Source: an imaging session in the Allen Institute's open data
# The inhibitory cells that peaked when the gratings stopped

For an hour, a mouse watched stripes flash on a screen while 458 inhibitory neurons in its primary visual cortex were recorded. Their strongest sustained activity came after the last flash. A quarter of the cells, mostly near the surface, climbed to about four times their usual running signal and stayed there until the recording ended. The same cells had risen more gently earlier in the hour, during long waits for a change that would bring water.

The rest of the session shows how this network divides its work. Cells in the upper layers follow the animal's state and, on average, hardly answer a repeated flash unless the mouse is moving. The deepest cells keep about a third of their response at rest. The network as a whole reports which grating is present and when it changes, whether or not the mouse still acts on it.

## The circuit and the experiment

Other work divides cortical inhibition among a few families. Parvalbumin cells inhibit the cell bodies of excitatory neurons and are strongly driven by sensory input. Somatostatin cells inhibit dendrites and other interneurons. VIP cells mainly inhibit somatostatin cells, and so can release excitatory neurons from inhibition. Neurogliaform cells and their relatives, common in layer 1, supply slow, diffuse inhibition. Here all inhibitory families carried the calcium indicator jGCaMP8s, so every assignment of a cell to a family below is a guess.

The cells lay in eight planes under one patch of cortex 400 µm wide. Depths ran from 36 to 316 µm, roughly from layer 1 to the border of layer 4, and each plane was imaged 9.5 times a second. Activity is given as the percentage rise of fluorescence over baseline (ΔF/F), and differences in it as points. A flash response is the rise from just before a flash to 0.15–0.35 s after its onset.

The mouse, a 110-day-old female, was at an early stage of learning to detect changes. A stationary grating appeared for a quarter of a second every three quarters of a second. Now and then it switched between vertical and horizontal, and a prompt lick earned water. Licking too early postponed the change. There were 4,803 flashes and 258 changes, 15 of which came with free water.

In the first 25 minutes the mouse reported 80% of changes (61 of 76) and licked at 14% of comparable repeats. In the last 26 minutes it reported only 4% (5 of 116). It ran on its wheel for 70% of the hour. During running, repeated flashes reliably excited 80% of the cells and suppressed 6%. The surrounding mesh of axons and dendrites, the neuropil, also responded, and subtracting its whole signal leaves 60% excited and 18% suppressed.

## A superficial group surges when the gratings end

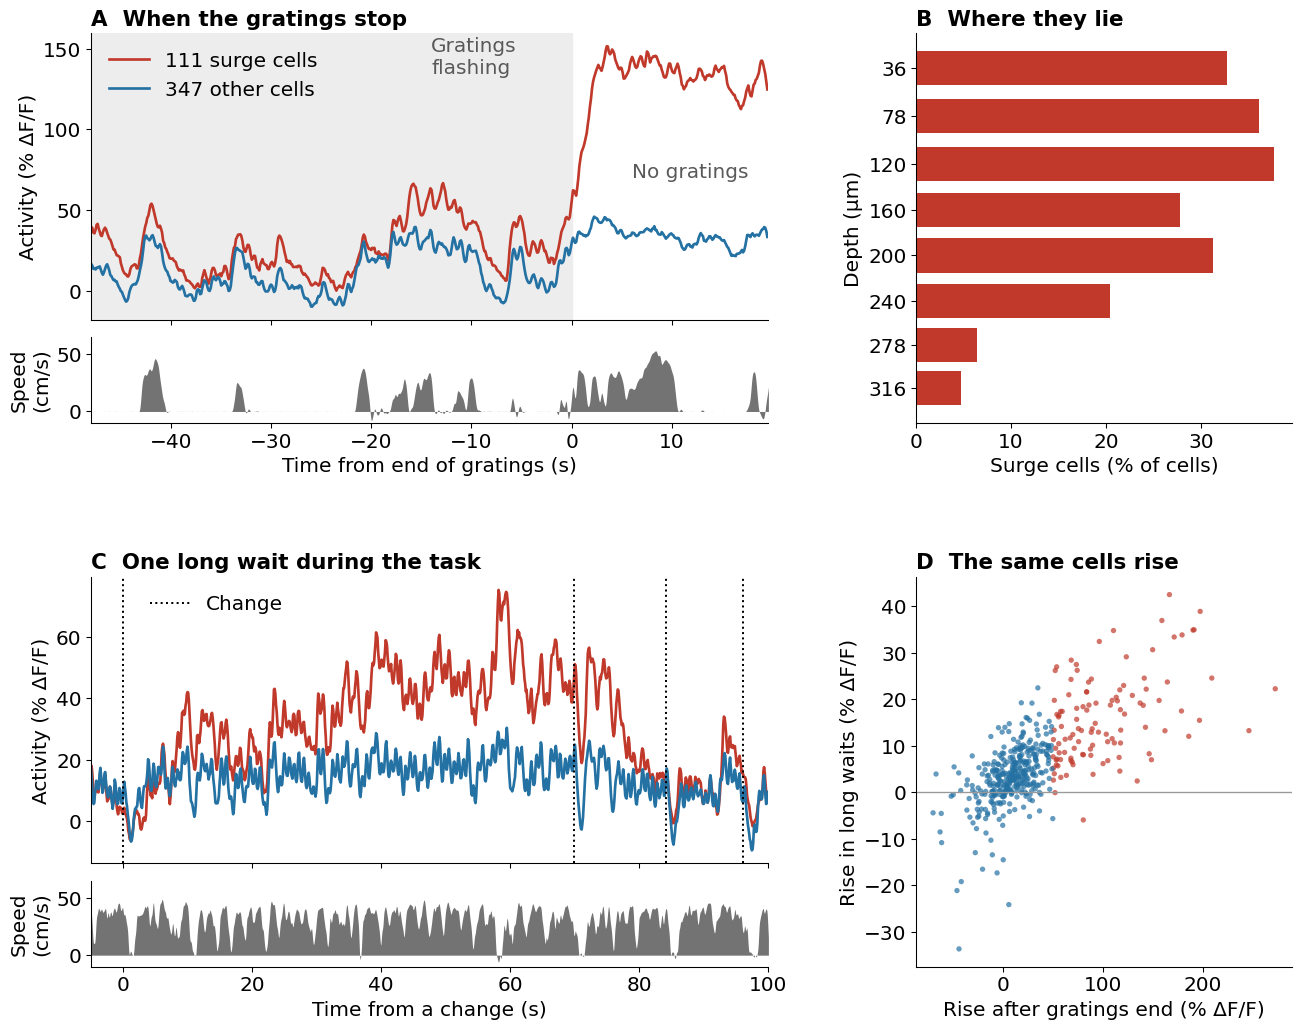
When the flashes ceased, the population averaged 58% ΔF/F over the last 17 seconds or so of the recording. No equally long stretch of the task had exceeded 39%. Most of the rise came from 111 cells, 24% of the total, each of which rose more than 50 points above its recent running level. I call them surge cells, though they are the upper end of a continuum. At no other time did more than 37 cells meet that criterion together.

The surge cells went from 34% to 135% ΔF/F, reaching their plateau about three seconds after the first missing flash (panel A). The other cells went from 26% to 34%. Surge cells made up 36% of the cells in the top three planes and 6% in the bottom two (panel B). They were weak visual responders, with flash responses of 2.4 points against 5.4 in the others.

Running does not explain the plateau. The mouse stood still for six seconds of it, and the surge cells held at 130%. Nor does stray light: their cell bodies brightened by 46%, while the neuropil around them brightened by 9%.

VIP cells are the natural candidates. In other experiments, high-contrast gratings suppress many of them (Millman and colleagues, 2020), and they ramp up when an expected familiar image is omitted (Garrett and colleagues, 2020). The end of the task could act as one very long omission, freeing them from inhibition that each flash had renewed.

Release from the gratings is probably only part of it. Before the task began, also without gratings, the surge cells were 12 points more active than in its first minute, while the other cells were 11 points less active. That fits suppression by the gratings, but falls far short of the surge. And during the final pause in running, the other cells also stayed high, although stillness normally brought them near baseline. The end of the task probably roused the mouse. It happened only once, and the record does not say what else changed in the apparatus at that moment.

## The same cells climb during long waits

Premature licks sometimes kept one grating flashing for a minute. In the first 25 minutes, 11 waits lasted longer than 30 seconds, and the surge cells climbed in 10 of them. Panel C shows one of the clearest. Beyond 30 seconds they stood 16 points above their level early in a wait (95% confidence interval 7 to 25), allowing for running, licking and the grating shown. The other cells gained 3 points.

The size of a cell's climb during waits predicted the size of its final surge, more than half an hour later (panel D; rank correlation 0.70). The relation was positive at all eight depths. These are not simply cells with large signals, since running raised them no more than it raised the others (21 against 24 points).

The climb is no clock. It was absent from the six long waits later in the session, when the mouse was losing interest and running less steadily. Similar bouts also arose at times without a long wait, and a cell's share in those predicted its final surge just as well (0.68). The group therefore shares a slow signal that is not specific to waiting.

My guess is that these cells share a slow arousing input, perhaps acetylcholine, which grows when events stop going as expected. That would unite an overdue reward with a vanished stimulus. Inhibitory subtypes are known to differ in their sensitivity to arousal, in step with their acetylcholine receptors and with how much axon they send to layer 1 (Bugeon and colleagues, 2022). Layer 1 types are therefore candidates alongside VIP cells. Without a measure of the pupil, a signal specific to expectation cannot be separated from general arousal.

## The upper layers answer repeated flashes mainly during movement

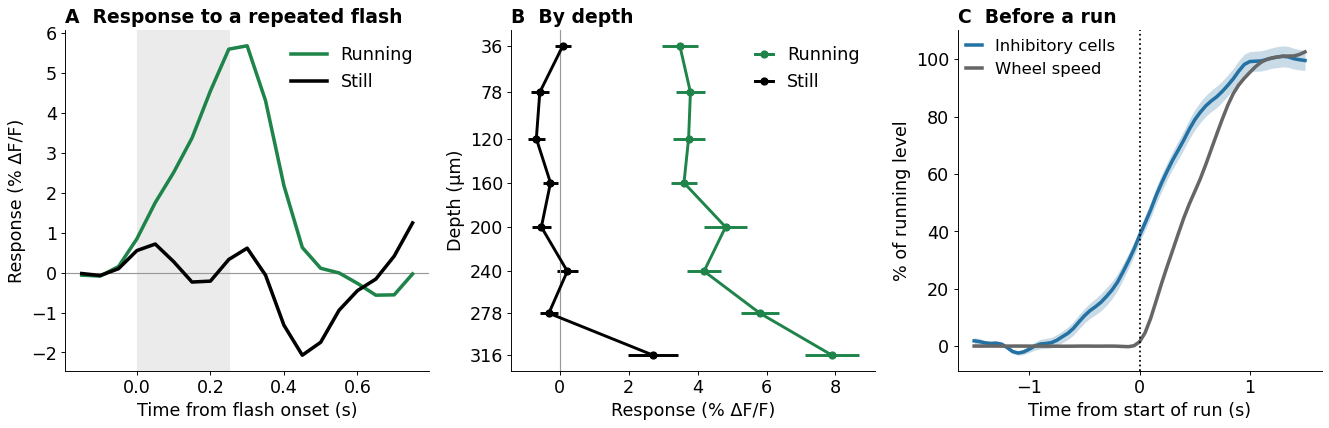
In the last 26 minutes the mouse alternated between running and standing, so the two states can be compared side by side. Running raised the overall activity of 97% of the cells, by a median of 21 points. The average response to a repeated flash was 4.7 points during running, but only 0.1 when the mouse stayed still before, during and after the flash (panel A). The effect was close to a switch. The response was already 3.5 points at speeds of 1–10 cm/s, and only 4.8 above 40 cm/s.

Depth mattered (panel B). In the upper seven planes, stillness cut the response from 4.2 points to −0.3. Only 12% of cells remained reliably excited, and 20% were suppressed. At 316 µm the response fell from 7.9 points to 2.7, and a third of cells remained excited. Running thus added about the same amount at both levels, but only the deepest cells had a net response for it to add to.

The deepest cells may lie within reach of strong input from the thalamus, which would drive them in any state. Cells above them may depend more on local excitatory neurons, whose visual responses grow with running. That explanation is an inference, and it rests on one deep plane. The broad increase agrees with earlier findings that running raises the activity of VIP, somatostatin and parvalbumin cells alike during visual stimulation (Pakan and colleagues, 2016). It does not fit a scheme in which running simply turns inhibition down.

The resting network was not blind. A change of grating still evoked 2.3 points in the upper planes, and the pattern of activity built up over repeats identified which of four gratings was showing on 84% of flashes. Its rhythm was different, too. Activity dipped after each flash ended, and 27% of cells then rose through the blank interval. This could be anticipation of the next flash, or merely recovery from the last.

## The cells lead a run, but say little about a lick

Across 66 starts from complete rest, the inhibitory population began to rise about half a second before the wheel turned (panel C of the same figure). It had completed 39% of its climb to running level by the first movement. The early rise appeared in 54 of the 66 starts and was reliable in 70% of cells. A slow calcium signal would tend to hide such a lead.

The timing rules out feedback from the turning wheel as the first cause. A central signal that prepares both the body and the cortex for movement is the likely source, although shifts of posture before the first step would have gone unseen.

Licks were much less clearly foreshadowed. The early flash response was 0.8 points larger before 153 mistaken licks than on flashes the mouse let pass, and 1.9 points larger before hits than misses. But the mouse was also running faster when those flashes arrived, and braked as they ended. Allowing for its speed around the flash and for the preceding response, these differences shrank to 0.3 and 1.0 points, and neither was distinguishable from zero. The session gives no firm evidence that these cells carry the decision.

## Neighbouring cells share a bias for where the stripes fall

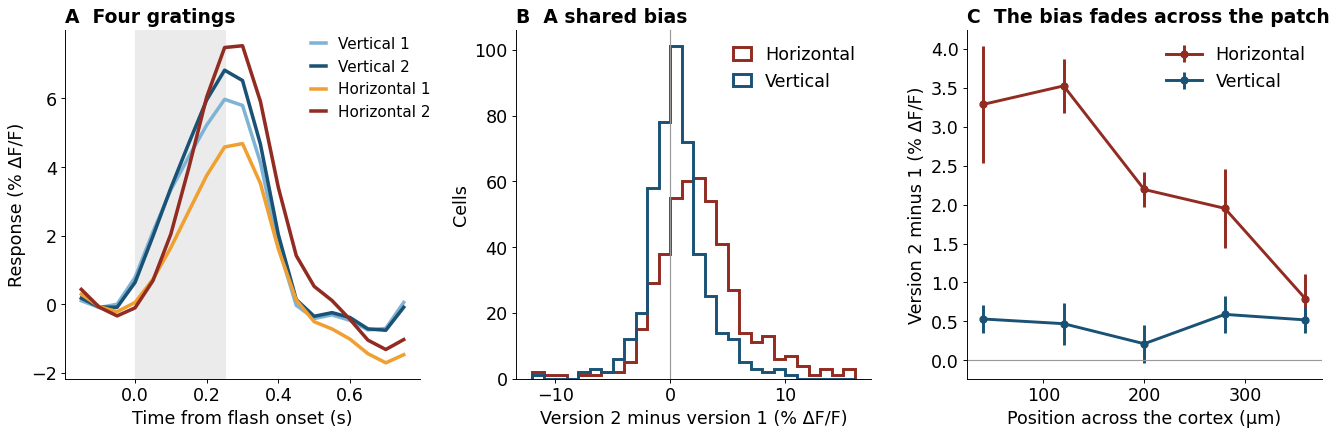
Each orientation came in two versions, rotated 180 degrees from each other. For a stationary grating, that leaves the orientation unchanged and should move only the positions of the light and dark bars. The task treated the two versions as identical. One might expect inhibitory cells to do the same, since they pool input from many differently tuned neighbours.

They did not. The two horizontal versions gave the weakest and the strongest average responses of all four gratings, 3.3 and 5.9 points (panel A). Of the 181 cells whose flash response distinguished them, 169 favoured the same version (panel B). Only 46 cells distinguished the two vertical versions. The population's pattern during a flash, which includes calcium left by earlier repeats, told the horizontal pair apart more than 99% of the time, and the vertical pair 86% of the time.

The horizontal bias varied smoothly across the cortex (panel C). It fell from 3.6 points in one third of the patch to 1.1 in the opposite third, and sloped the same way in all eight planes. The neuropil shared the bias, so contamination may inflate it. Even with the whole neuropil signal subtracted, however, the cells split 111 to 19.

What the cells shared was mostly timing. Averaged over flash and blank together, the two horizontal versions produced almost equal activity, 18.6% and 18.9% ΔF/F. On that measure preferences were far more balanced, 136 cells to 102. One version concentrated activity into the flash, while the other spread it into the blank.

The map of visual space offers a simple explanation. In the published version of this task each bar is about 12 degrees wide (Garrett and colleagues, 2020), so much of a small cortical patch may look at the same bar. Swapping light for dark would then change the input to nearly all its cells together, and pooling neighbours would preserve that bias. Mouse visual cortex also has domains that favour light or dark (Tring and colleagues, 2022), which could contribute. Receptive fields were not mapped here, so both accounts remain untested.

## Preferences outlast the mouse's interest

Individual cells kept their tastes. Among 143 cells whose flash responses were selective in the first 25 minutes, 67% had the same favourite grating in the last 26. Splitting the same stretches at random gave 68%, so nearly all the apparent switching was measurement noise. A readout built from early activity named the correct grating on 91% of late running flashes, against 95% for one built from late activity and 25% by chance. Whatever made the mouse give up left this sensory code largely intact, as expected if it rests on stable connections.

The calcium pattern did seem to remember. On the first flash after a change, it still indicated the old orientation 88% of the time, and it was only halfway to the new one on the second flash. But firing estimated from the same signals switched on the first flash. Most of this apparent memory is probably calcium lingering in the cells.

## The change signal survives when the mouse stops reporting

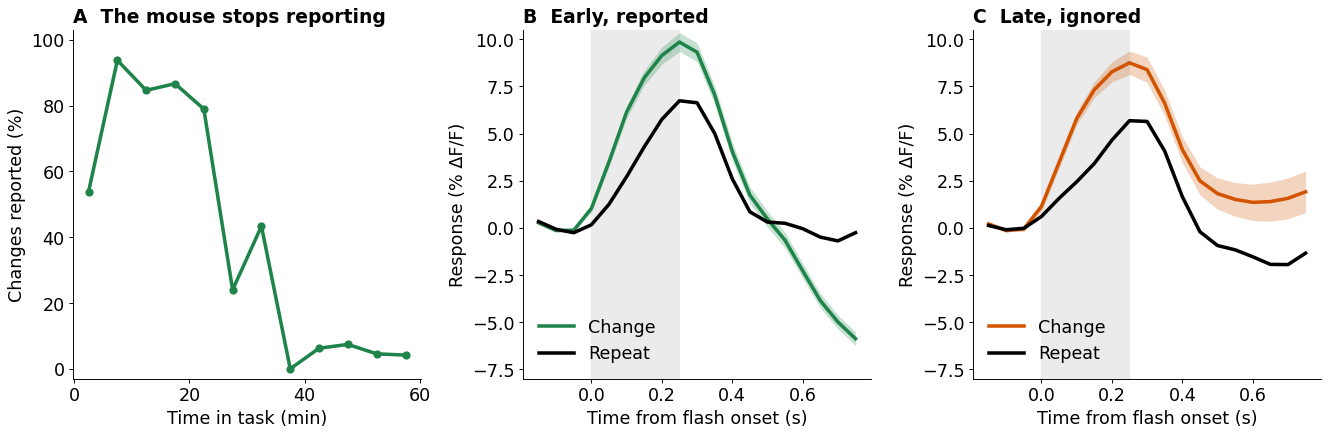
During running, a newly changed grating evoked 58% more response than repeats of that same grating. The change raised the response in 44% of cells and lowered it in 5%. The proportional boost was greater near the surface, 85% in the top three planes against 44% in the bottom two, mainly because the superficial cells responded less to repeats.

The mouse's performance collapsed (panel A), but this signal did not. With the mouse running in both cases, the extra response was 3.0 ± 0.5 points for 59 early changes that it reported (panel B). It was 3.2 ± 0.5 points for 35 late changes that it ignored (panel C). Within a quarter of a second, a readout of the population's pattern ranked a change above a repeat in 99% of comparisons for hits and 97% for misses. The 14 changes missed during early running were an exception, with only 0.6 ± 0.6 extra points, though the mouse was running more slowly at those moments.

The late misses show that the boost needs neither a lick nor engagement in the task. The simplest mechanism is adaptation: a new orientation arrives through inputs that the preceding flashes have not tired. Those misses probably arose beyond this circuit, in motivation or the choice of action.

Reported and ignored changes parted ways about half a second after onset. As the mouse slowed from 37 to 3 cm/s to drink, 443 of the 458 cells fell below their earlier level, and only two rose. Stopping explains only part of this. In the first 34 minutes, the population fell 15 points at 75 rewarded stops but only 5 at 45 similarly brief stops without water. Among those dry stops, it fell 9 points when the mouse licked and 2 when it did not. Licking and drinking may quiet these cells, although movement of the brain during licking could contribute.

Reward is known to excite VIP cells across the cortex, though often slowly in visual cortex (Szadai and colleagues, 2022). Here 13% of cells were elevated two to four seconds after the water arrived, but about as many were depressed, and the population as a whole had merely returned to its earlier level.

## What this session suggests

In this one mouse, inhibition in visual cortex worked on three timescales. Within a fraction of a second it followed the stripes, most strongly in the deepest cells, and signalled their changes at both shallow and deep levels. Over about a second, almost the whole network rose before the first step of a run and fell when the mouse rested or drank. Over tens of seconds, a mostly superficial group followed something else, which grew during long waits early in the hour and was greatest when the task ended. If those cells are VIP cells, their surge would tend to release excitatory neurons from inhibition. If they are neurogliaform cells, it would damp the dendrites that receive feedback from other areas. Their molecular identity would decide between these nearly opposite meanings.

